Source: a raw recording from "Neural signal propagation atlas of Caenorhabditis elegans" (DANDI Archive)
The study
The authors stimulate single head neurons of immobilized, awake C. elegans one at a time, usually about every 30 s, with a cell-sized two-photon spot while imaging calcium across the head, to measure how activity propagates between neurons and compare this with the anatomical wiring.

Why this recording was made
It is a short excerpt from one of many such recordings (113 wild-type-background animals), not chosen for what it shows. An L4 larva, strain AML462 (wild-type background), expresses nuclear GCaMP6s (brighter = more calcium) and the light-activated actuator GUR-3/PRDX-2 throughout its neurons. Left: fluorescence; small spots are neuronal nuclei, much larger blobs are probably not neurons. Right: dF/F against the first 7 s, orange up, blue down, saturating at ±73%, each frame averaged with the one before. The clip runs 0 to 58.49 s, 118 frames, 2 volumes/s. Pulses: aimed at AWBL, 7.3–7.8 s (69% from left, 32% from top of each panel); at FLPL, 38.1–38.6 s (52%, 38%). A ring marks the aim from 3 s before a pulse, red during it. Each frame is a maximum projection of about 25 planes, so depth is lost. Motion and bleaching are uncorrected; movement gives paired orange and blue edges, and a flash only during a pulse may be laser artefact. Scale not recorded; view may be rotated or mirrored.

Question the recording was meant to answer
Does calcium change in the targeted neuron or in other neurons after each pulse, and if so where, when and in which direction?

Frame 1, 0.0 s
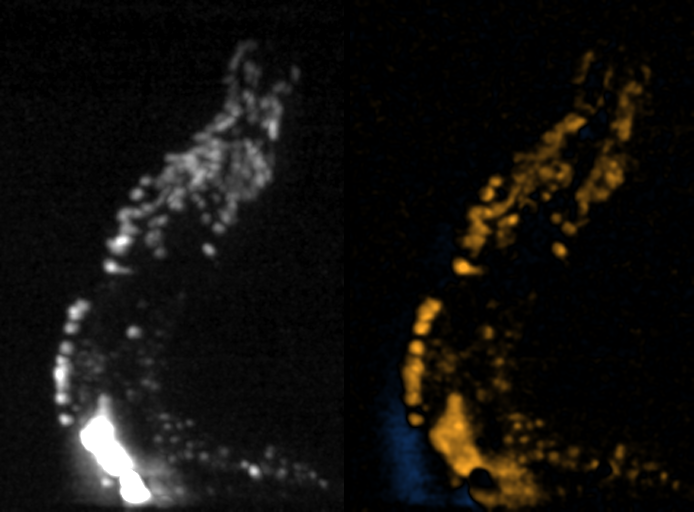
The head nervous system of this L4 worm is at rest before any stimulus. Neuronal nuclei crowd the ganglia around the nerve ring, where most head neurons make their synapses. The beaded row running back along the outer body curve is probably ventral cord motor neurons, and the huge saturated body behind is probably not neuronal. Most worm neurons signal with graded potentials: depolarisation opens calcium channels, calcium drives transmitter and neuropeptide release, and gap junctions pass current directly. Nuclear GCaMP6s reports this calcium with some delay, as it must reach the nucleus.

The pulses will open the GUR-3/PRDX-2 pathway first in AWBL, an olfactory neuron known to drive avoidance of repellent odours, then in FLPL, a nociceptive head touch neuron thought to drive reversal through its synapses onto command interneurons (PMC3145979). Any spread would reveal functional coupling, synaptic or extrasynaptic.

Nearly every nucleus now reads above the 7 s baseline mean, but so do the large non-neuronal body and the tissue near it. A shared elevation of this kind reflects how this one volume was sampled, as it is the only one whose dF/F has no earlier volume to average with, and not synchronous neuronal firing. Uneven resting brightness among nuclei could reflect either calcium or expression level, so no neuron can yet be called active.

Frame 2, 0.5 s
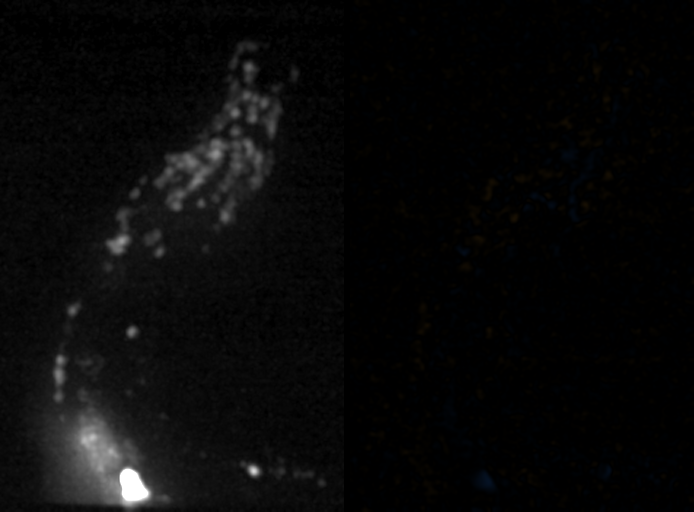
The head neurons are at rest, and the apparent elevation at 0.0 s was almost certainly not neural activity. Within one volume it disappears from the ganglia, the ventral cord and the large non-neuronal body alike, leaving only faint, mixed flicker around the baseline. Calcium could not do this: GCaMP6s typically takes a second or more to decay, longer still in nuclei, and neurons would not all fall silent together with non-neuronal tissue.

Several cord nuclei and many faint posterior nuclei also drop out of the fluorescence view altogether, while others stay in place. The first volume therefore probably sampled a different or larger depth range than this one.

No neuron now stands out above its own baseline, including near AWBL's expected position. This quiet state, rather than the first volume, is the reference for judging the AWBL pulse.

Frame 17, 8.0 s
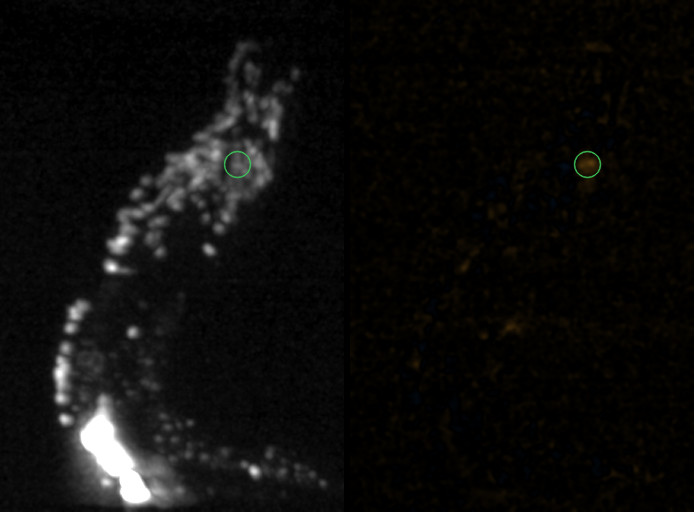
AWBL has just been stimulated, but its calcium response cannot yet be separated from the laser. A weak, diffuse dF/F increase fills the aimed site, and the dF/F is averaged with a volume that overlaps the pulse. A small bright spot inside the aim at 7.0 s is not earlier activity: background outside the worm already rises in that volume, so it overlaps the start of the pulse, and the site is at baseline up to 6.5 s. In other worms of this dataset a targeted nucleus also flashes during its pulse, drops back, and only then rises over several seconds. A real response should therefore now grow.

One small neuron posterior to AWBL has already had a spontaneous transient. Its nucleus brightens by about 40% at 4.0 s and is back near its starting level by 7.0 s, before AWBL could have influenced it.

No other neuron shows a convincing response, so spread from AWBL is not yet visible. The faint patch inside the body curve appears only in the volumes around the pulse, so scattered light is a likely cause.

Cord and posterior nuclei appear in every second volume, so depth coverage alternates, independent of neural activity.

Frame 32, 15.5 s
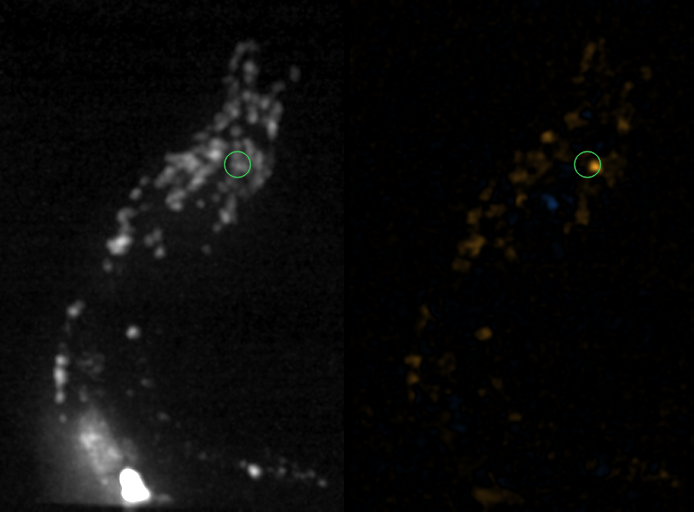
AWBL, or a neuron immediately beside it, is now in a sustained calcium response. After the flash of the pulse its nucleus is back near baseline at 8.0 s, is up by about 40% at 9.0 s and has nearly doubled by 10.0 s; it stays close to that level through 15.0 s. This delayed, persistent rise is not scattered light. A nucleus at the same spot also flashed during the pulse, as expected for the cell under the laser, although the spot is off-centre in the aim, so identity remains slightly uncertain. Prolonged depolarisation and slow clearance of nuclear calcium probably both contribute.

A second nucleus, level with AWBL but farther toward the cord side, climbs at nearly the same time: about 25% above baseline at 9.0 s and 35-50% at 11-15 s. It is the best candidate so far for a neuron recruited by AWBL, though one trial cannot show a connection.

The small neuron posterior to AWBL is now below the baseline mean, but its fall began at about 4.5 s, before the pulse, and simply continues. It is recovering from its own transient rather than being inhibited.

The widespread rise now, cord included, is not spread: it comes from brighter shallow volumes, while the full-depth volumes stay flat.

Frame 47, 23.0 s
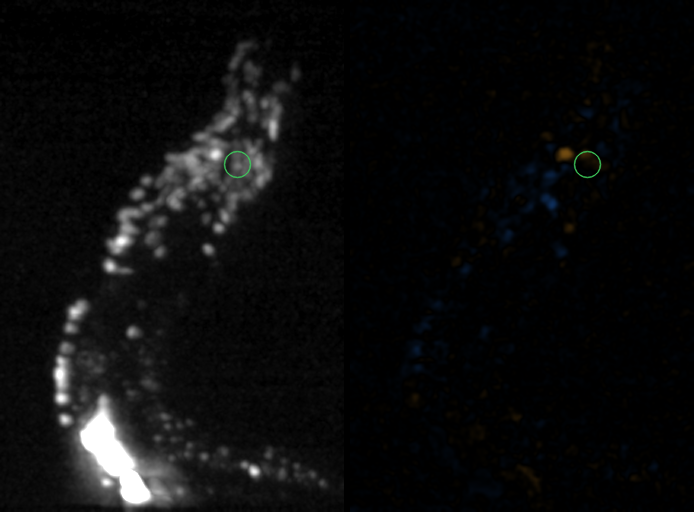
AWBL, or the neuron beside it, is slowly clearing its calcium as another neuron becomes active. In volumes of matched depth its nucleus falls from about 80% above baseline at 15.0 s to 55% at 16-17 s, 30-40% at 19-20 s and about 20% at 23.0 s. This smooth decline suggests that depolarisation has ended and pumps are removing calcium; its abrupt look at 17-19 s owes much to dimmer shallow volumes.

A nucleus next to AWBL, toward the cord side, starts to rise at about 16 s and is strongest at 23.0 s, more than 50% above baseline, when it also brightens in raw fluorescence. Its rise against flat neighbours supports real calcium entry. Starting some 8 s after the pulse, it is late for direct synaptic drive; slow peptide signalling, a multi-step route or spontaneous activity are all possible.

The early candidate farther toward the cord side peaks near 16 s, about 60% above baseline, and falls back to 10-20% by 21-22 s. It therefore rises and falls almost together with AWBL, which strengthens it as a follower.

The small neuron posterior to AWBL settles at a steady low level from about 17-19 s, as expected when a spontaneous transient has fully decayed. The widespread rise at 15.5 s reverses across ganglia and cord by 18.0-19.0 s, confirming it was not spread.

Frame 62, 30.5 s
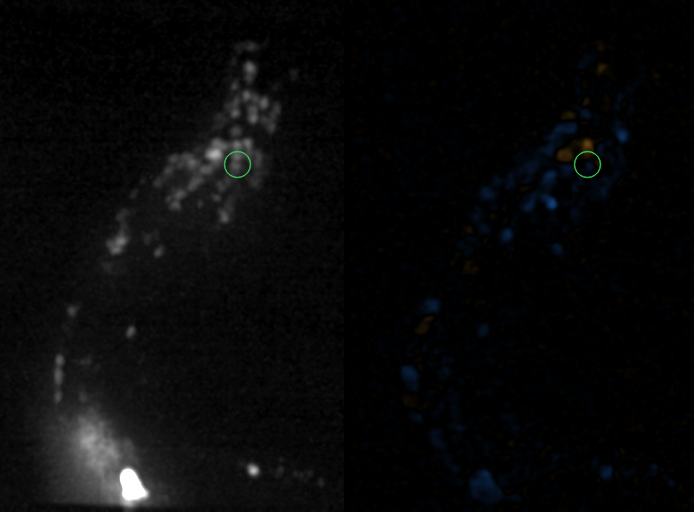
The neuron beside AWBL is holding its calcium high rather than firing a brief transient. Its nucleus stays raised from 23.0 to 29.0 s, mostly 40-60% above baseline, while the shared signal around it rises, falls and rises again, and it remains elevated at 30.5 s. Such a plateau probably reflects sustained depolarisation plus slow nuclear clearance. It could be a self-sustaining active state or slow modulation, but one trial cannot tie it to AWBL.

Two cord neurons, one near the front of the cord and one farther back in the row, step up together at 28.0 s, each by roughly 20-30%, while the median nucleus does not change. They hold that level in the full-depth volumes to 30.0 s. A shared, spontaneous input to the motor circuit is a plausible cause, since the AWBL pulse ended 20 s earlier.

The small neuron posterior to AWBL stays at its low resting level. The widespread drop at 30.5 s is not network silencing: it affects only shallow volumes and includes the non-neuronal body. A second raised nucleus, at the anterior edge of the AWBL aim, is clear by 29.5-30.0 s in volumes of both depths, about 50% above baseline, so renewed activity of a cell there is likely.

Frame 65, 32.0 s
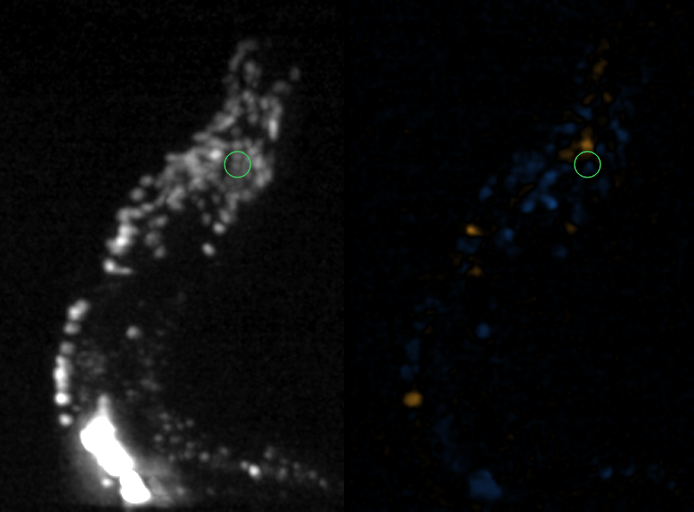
Two ventral cord neurons, probably motor neurons, are becoming more active together while most of the row stays near or below baseline. Both had already stepped up at 28 s; at 32.0 s the one near the front of the cord jumps from about 35% to 90% above its own baseline, and the more posterior one, whose brightest part is near the display limit, rises again in the same volume. Two separated cells stepping at the same moments, with others between them quiet, favours shared input over movement or sampling. Ventral cord A-type motor neurons are known to generate intrinsic rhythmic activity and to receive command from AVA (PMC5780044), so either a local or a descending drive is possible. These changes begin about 20 s after the AWBL pulse and before the FLPL pulse, so they look spontaneous.

The nucleus at the anterior edge of the AWBL aim persists and has doubled by 32.0 s, making it a strong candidate for real activity, though not identifiable as AWBL. The neuron on AWBL's cord side is weakening, so its plateau may be ending. The small neuron posterior to AWBL stays low.

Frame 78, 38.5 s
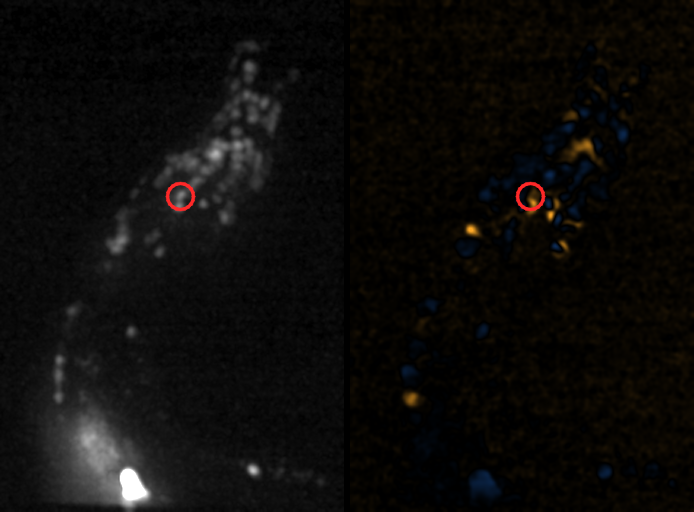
FLPL is being stimulated now, but a calcium response cannot yet be assigned to it. The raised signal at the lower edge of its aim was absent at 37.5 s, yet dF/F also rises across the empty background during the pulse, as stray laser light would do. Nearby nuclei on the side away from the cord show new paired rises and falls, and some are doubled within the 38.0 s volume, so tissue there moves briefly, perhaps a small contraction, possibly of the pharynx.

The small neuron posterior to AWBL, steadily low up to 37.5 s, roughly doubles in brightness at 38.0 and 38.5 s. It lies among these moving nuclei, so part of the change may be movement, but its nucleus shifts only slightly and does not simply trade brightness with a dark edge. A real calcium rise with this pulse is therefore possible and needs the next volumes.

The neuron near the front of the cord continues to climb, to about 150% above baseline by 37.0 s, and the more posterior cord neuron remains elevated. Both preceded the pulse, consistent with a persistent depolarised state. The patch anterior to AWBL persists, but its neighbouring nuclei cannot be separated.

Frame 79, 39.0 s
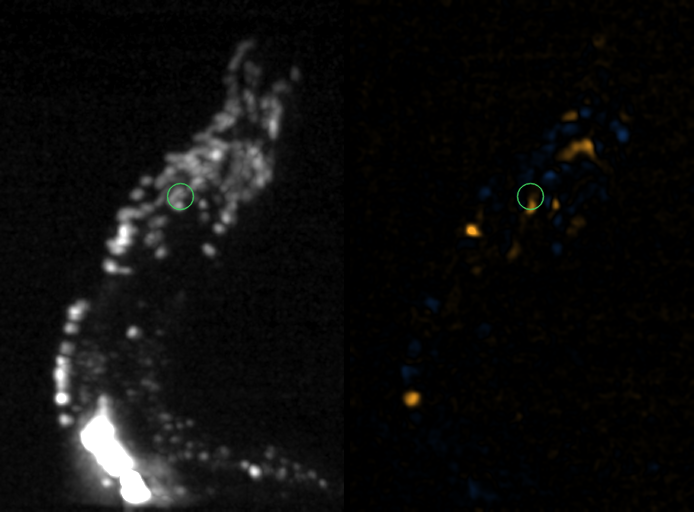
A small neuron between FLPL and AWBL is now clearly brighter, while FLPL's own calcium rise is still unproven 0.4 s after the pulse. The small neuron's nucleus is nearly three times as bright as at 37.0 s, in a volume of the same depth range, and lies within a nucleus's width of its old place. The stray glow outside the worm has gone and nearby movement has eased, so a genuine calcium rise is likely. It began during the pulse, which fits fast spread from FLPL, direct excitation by stray laser light, or activity tied to the contraction beside it.

At FLPL the small raised signal at the lower edge of the aim remains, but the dF/F is averaged with the volume overlapping the pulse, and the nuclei there are not distinctly bright. Nuclear calcium should lag, so a true response should strengthen over the next few seconds.

The cord and posterior nuclei reappear brightly in fluorescence, yet most stay near or below baseline in dF/F, so this is deeper sampling rather than motor circuit recruitment. The two cord neurons active before the pulse stay high, supporting sustained depolarisation independent of FLPL. Faint positive patches behind FLPL are too new to call.

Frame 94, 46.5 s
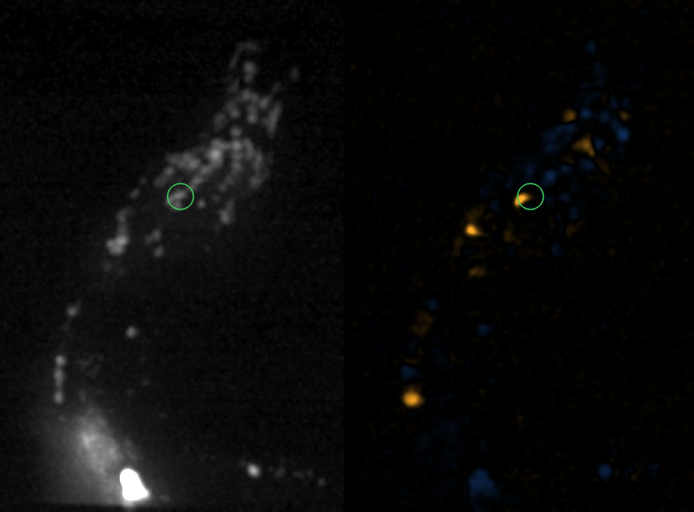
FLPL, or a neuron touching it, is now in a sustained calcium response. A compact signal at the cord-side edge of its aim starts at 42.0-43.0 s, reaches about 85% above baseline by 44.0 s and more than doubles by 46.0 s. The weaker signal at 39.0 s lay at a different place and was gone by 40.0 s, so it was probably pulse carry-over or movement. A lag of about 4 s fits direct drive: stimulated ADEL and IL1DL in other worms of this dataset also rise several seconds after their pulses. The off-centre position still allows a neighbour.

The small neuron between FLPL and AWBL is the clearest possible spread. It stays bright and in place at 42.0-45.0 s, peaking near 42 s, then falls toward its pre-pulse level. Nearby tissue moves again at 41.0-41.5 s, but the elevation outlasts that movement by several seconds. Because it had a similar transient near 4 s, without any pulse, coincidence remains possible.

A nucleus behind FLPL also begins to climb, from clearly below baseline before the pulse to about 30% above it at 46.0 s. The speckled rise at 41.5 s is brief and follows movement and a brighter shallow volume. The two earlier cord neurons hold their plateaus, while the patch anterior to AWBL has weakened.

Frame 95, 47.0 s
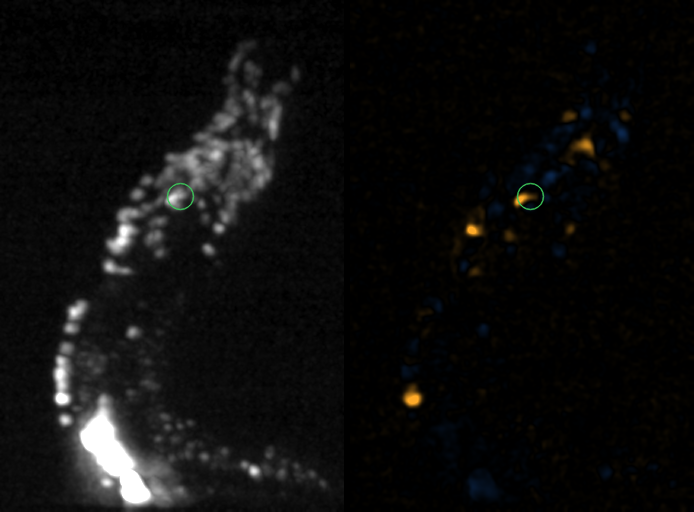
FLPL, or the neuron touching it, is holding its calcium response 8.4 s after the pulse. Its compact rise at the cord-side edge of the aim keeps its place and strength, more than double its baseline in volumes of matched depth, and a bright nucleus lies at the same site in fluorescence. Persistence supports real calcium entry, though identity is still open.

A nucleus behind FLPL is also strengthening, now about 50% above baseline after being below it before the pulse, so it is a candidate late follower. The small neuron between FLPL and AWBL is well below its peak but not yet back to its pre-pulse level.

The cord is not being recruited as a whole. Its nuclei, the posterior nuclei and the large non-neuronal body all brighten together within half a second, yet most cord nuclei stay near or below baseline in dF/F. The posterior cord neuron is the exception: it stays strongly raised and is now among the brightest in its row, consistent with a sustained depolarised state. The front-of-cord neuron also holds.

The patch anterior to AWBL strengthens again, so its weakening at 46.5 s was probably at least partly sampling. A small spot posterior to AWBL, away from the cord, sharpens, but only by flicker-sized amounts, so it is not evidence of spread from FLPL.

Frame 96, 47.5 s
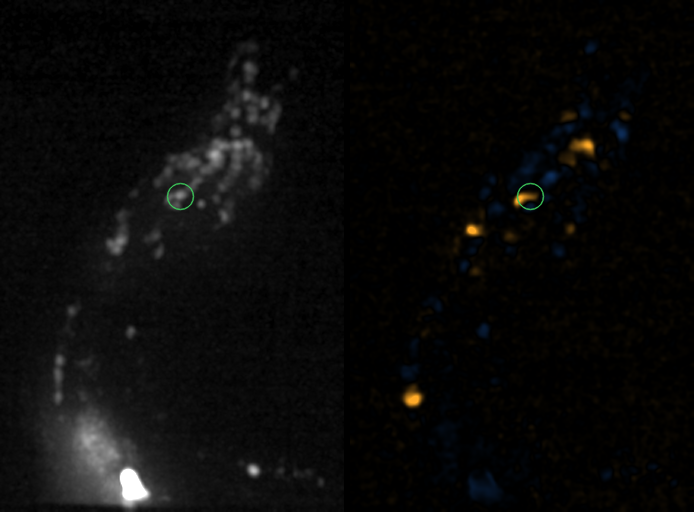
FLPL, or the neuron touching it, keeps its calcium raised 9 s after the pulse, and the network pattern is otherwise unchanged. The compact rise at the cord-side edge of the aim has almost the same shape and strength as at 47.0 s. Meanwhile cord, posterior nuclei and non-neuronal body dim together in fluorescence. Half a second is too fast for GCaMP6s to clear from so many nuclei, so this is the return to shallower sampling, not silencing of the motor circuit.

The front-of-cord and posterior cord neurons also remain raised. The posterior one no longer outshines its row in fluorescence, so its dF/F partly reflects the brighter previous volume averaged in; this is no evidence that its depolarisation ended.

The patch anterior to AWBL persists, as does the small spot posterior to AWBL, though slightly weaker. Slightly deeper negative signals between AWBL and FLPL are within the sampling flicker, so neither excitation nor inhibition by FLPL is shown.

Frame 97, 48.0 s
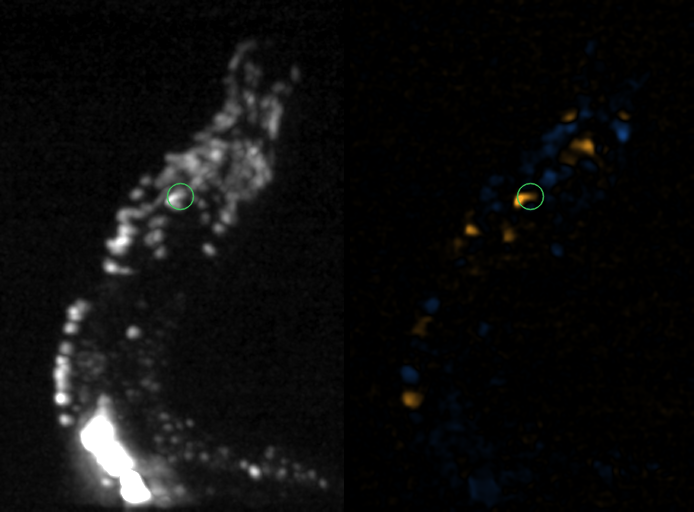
FLPL, or the neuron touching it, is still holding its calcium high about 9.4 s after the pulse. Its compact rise at the cord-side edge of the aim keeps its place and strength as sampling deepens again, and a bright nucleus sits at the same site.

The nucleus behind FLPL has risen sharply, to about 85% above baseline from 50% one second earlier, and stays at the same place while its neighbours change little. It is becoming a credible late follower of FLPL, although one trial cannot exclude coincidence. The faint patch farther back along the cord lies beside a negative one, suggesting movement, and does not show spread.

The posterior cord neuron once more outshines its row, so its dimming at 47.5 s was sampling and its sustained calcium rise continues. The nucleus just ahead of it stays below baseline, so activity is confined to individual cord cells rather than shared along the row. The other cord and posterior nuclei and the non-neuronal body all reappear within half a second without a matching dF/F rise, so they are not being recruited. The front-of-cord neuron is weaker but still raised.

The small spot posterior to AWBL on the side away from the cord has gone, so its apparent persistence was probably flicker.

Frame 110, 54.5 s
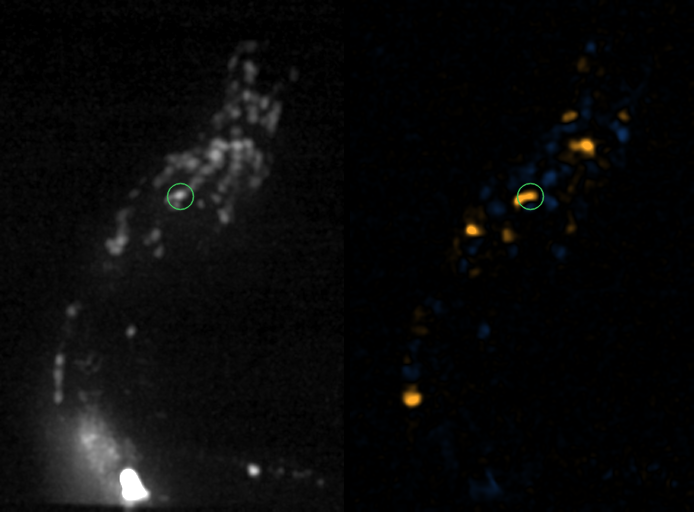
FLPL, or the neuron touching it, is holding a plateau rather than a brief transient: at 54.0 s its calcium is still more than double its baseline, about 15 s after the pulse. AWBL had fallen to about a third of its peak by 12 s after its own pulse, so this cell probably stays depolarised longer or clears calcium more slowly. The raised area also spreads from the cord-side edge into the centre of the aim, where the signal climbs from about 50% at 48.0 s to about 100% above baseline at 54.0 s. Either one elongated nucleus or a second cell, possibly FLPL itself, is filling with calcium more slowly.

The nucleus behind FLPL is now a strong candidate follower. It peaks at about 135% above baseline at 52.0 s and remains high afterwards. A rise building over more than 10 s suggests a slow or indirect route, if FLPL causes it at all. The small neuron between FLPL and AWBL has meanwhile returned to near its pre-pulse level by 51-53 s, completing its transient.

The front-of-cord and posterior cord neurons remain strongly raised, each beside quieter neighbours, consistent with persistent depolarisation that preceded FLPL stimulation. The patch anterior to AWBL also persists. The broad rise across the ganglia at 50.0-51.0 s largely reverses by 52.5 s, so it is not spread.

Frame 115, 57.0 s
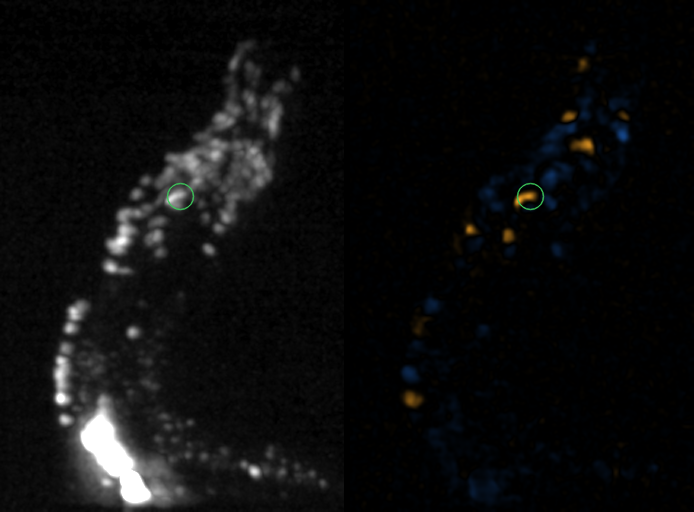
FLPL, or the neuron touching it, is still holding its calcium high 18.4 s after the pulse. Its compact rise stays in place while much of the surrounding ganglion falls further below baseline at 56.5-57.0 s, so it does not simply follow the shared signal. Sustained depolarisation plus slow nuclear clearance remains the likely basis. The wider drop, which includes the non-neuronal body, comes with an especially dim volume at 56.5 s and is probably sampling, not inhibition by FLPL.

The candidate follower behind FLPL is clear again from 55.5 s and persists against that drop, so its weakening at 54.5 s was not the end of its response. However, a negative spot touches it, so slight movement is still possible and a link to FLPL unproven.

The posterior cord neuron remains the brightest in its row in each deep volume, so its weaker dF/F at 57.0 s does not show repolarisation. The front-of-cord neuron and the patch anterior to AWBL also look weaker, but within the flicker.

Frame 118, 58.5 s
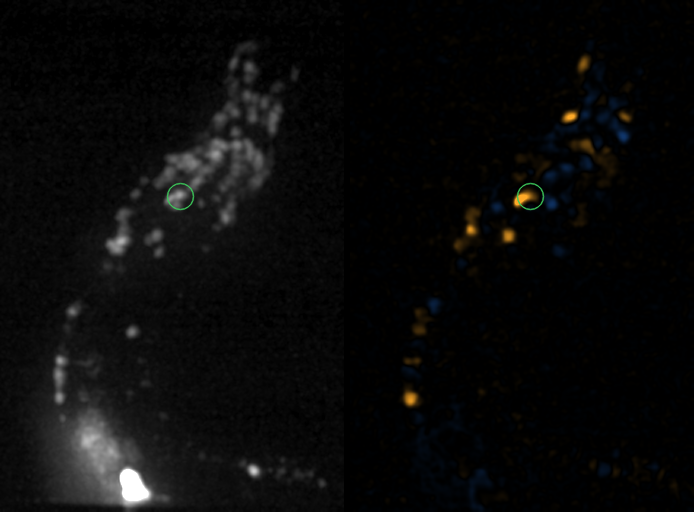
FLPL, or the neuron touching it, is still holding its calcium high almost 20 s after the pulse, with no sign of recovery as the recording ends. Its compact rise persists through two changes of depth and is slightly stronger at 58.5 s, so depolarisation probably continues, though its identity remains open.

The candidate follower behind FLPL dips at 58.0 s and is clear again at 58.5 s, when the negative spot touching it has largely faded. That weakens simple movement as the explanation, but one trial cannot prove a connection.

The posterior cord neuron stays brightest in its row in both deep volumes, and the front-of-cord neuron remains raised, so both plateaus, which preceded FLPL stimulation, outlast the clip. The patch anterior to AWBL becomes weaker and more diffuse, while a nucleus farther forward stays raised.

The ganglia and cord shift upward together at 58.5 s, reversing the earlier drop. This supports sampling rather than inhibition or late network recruitment.

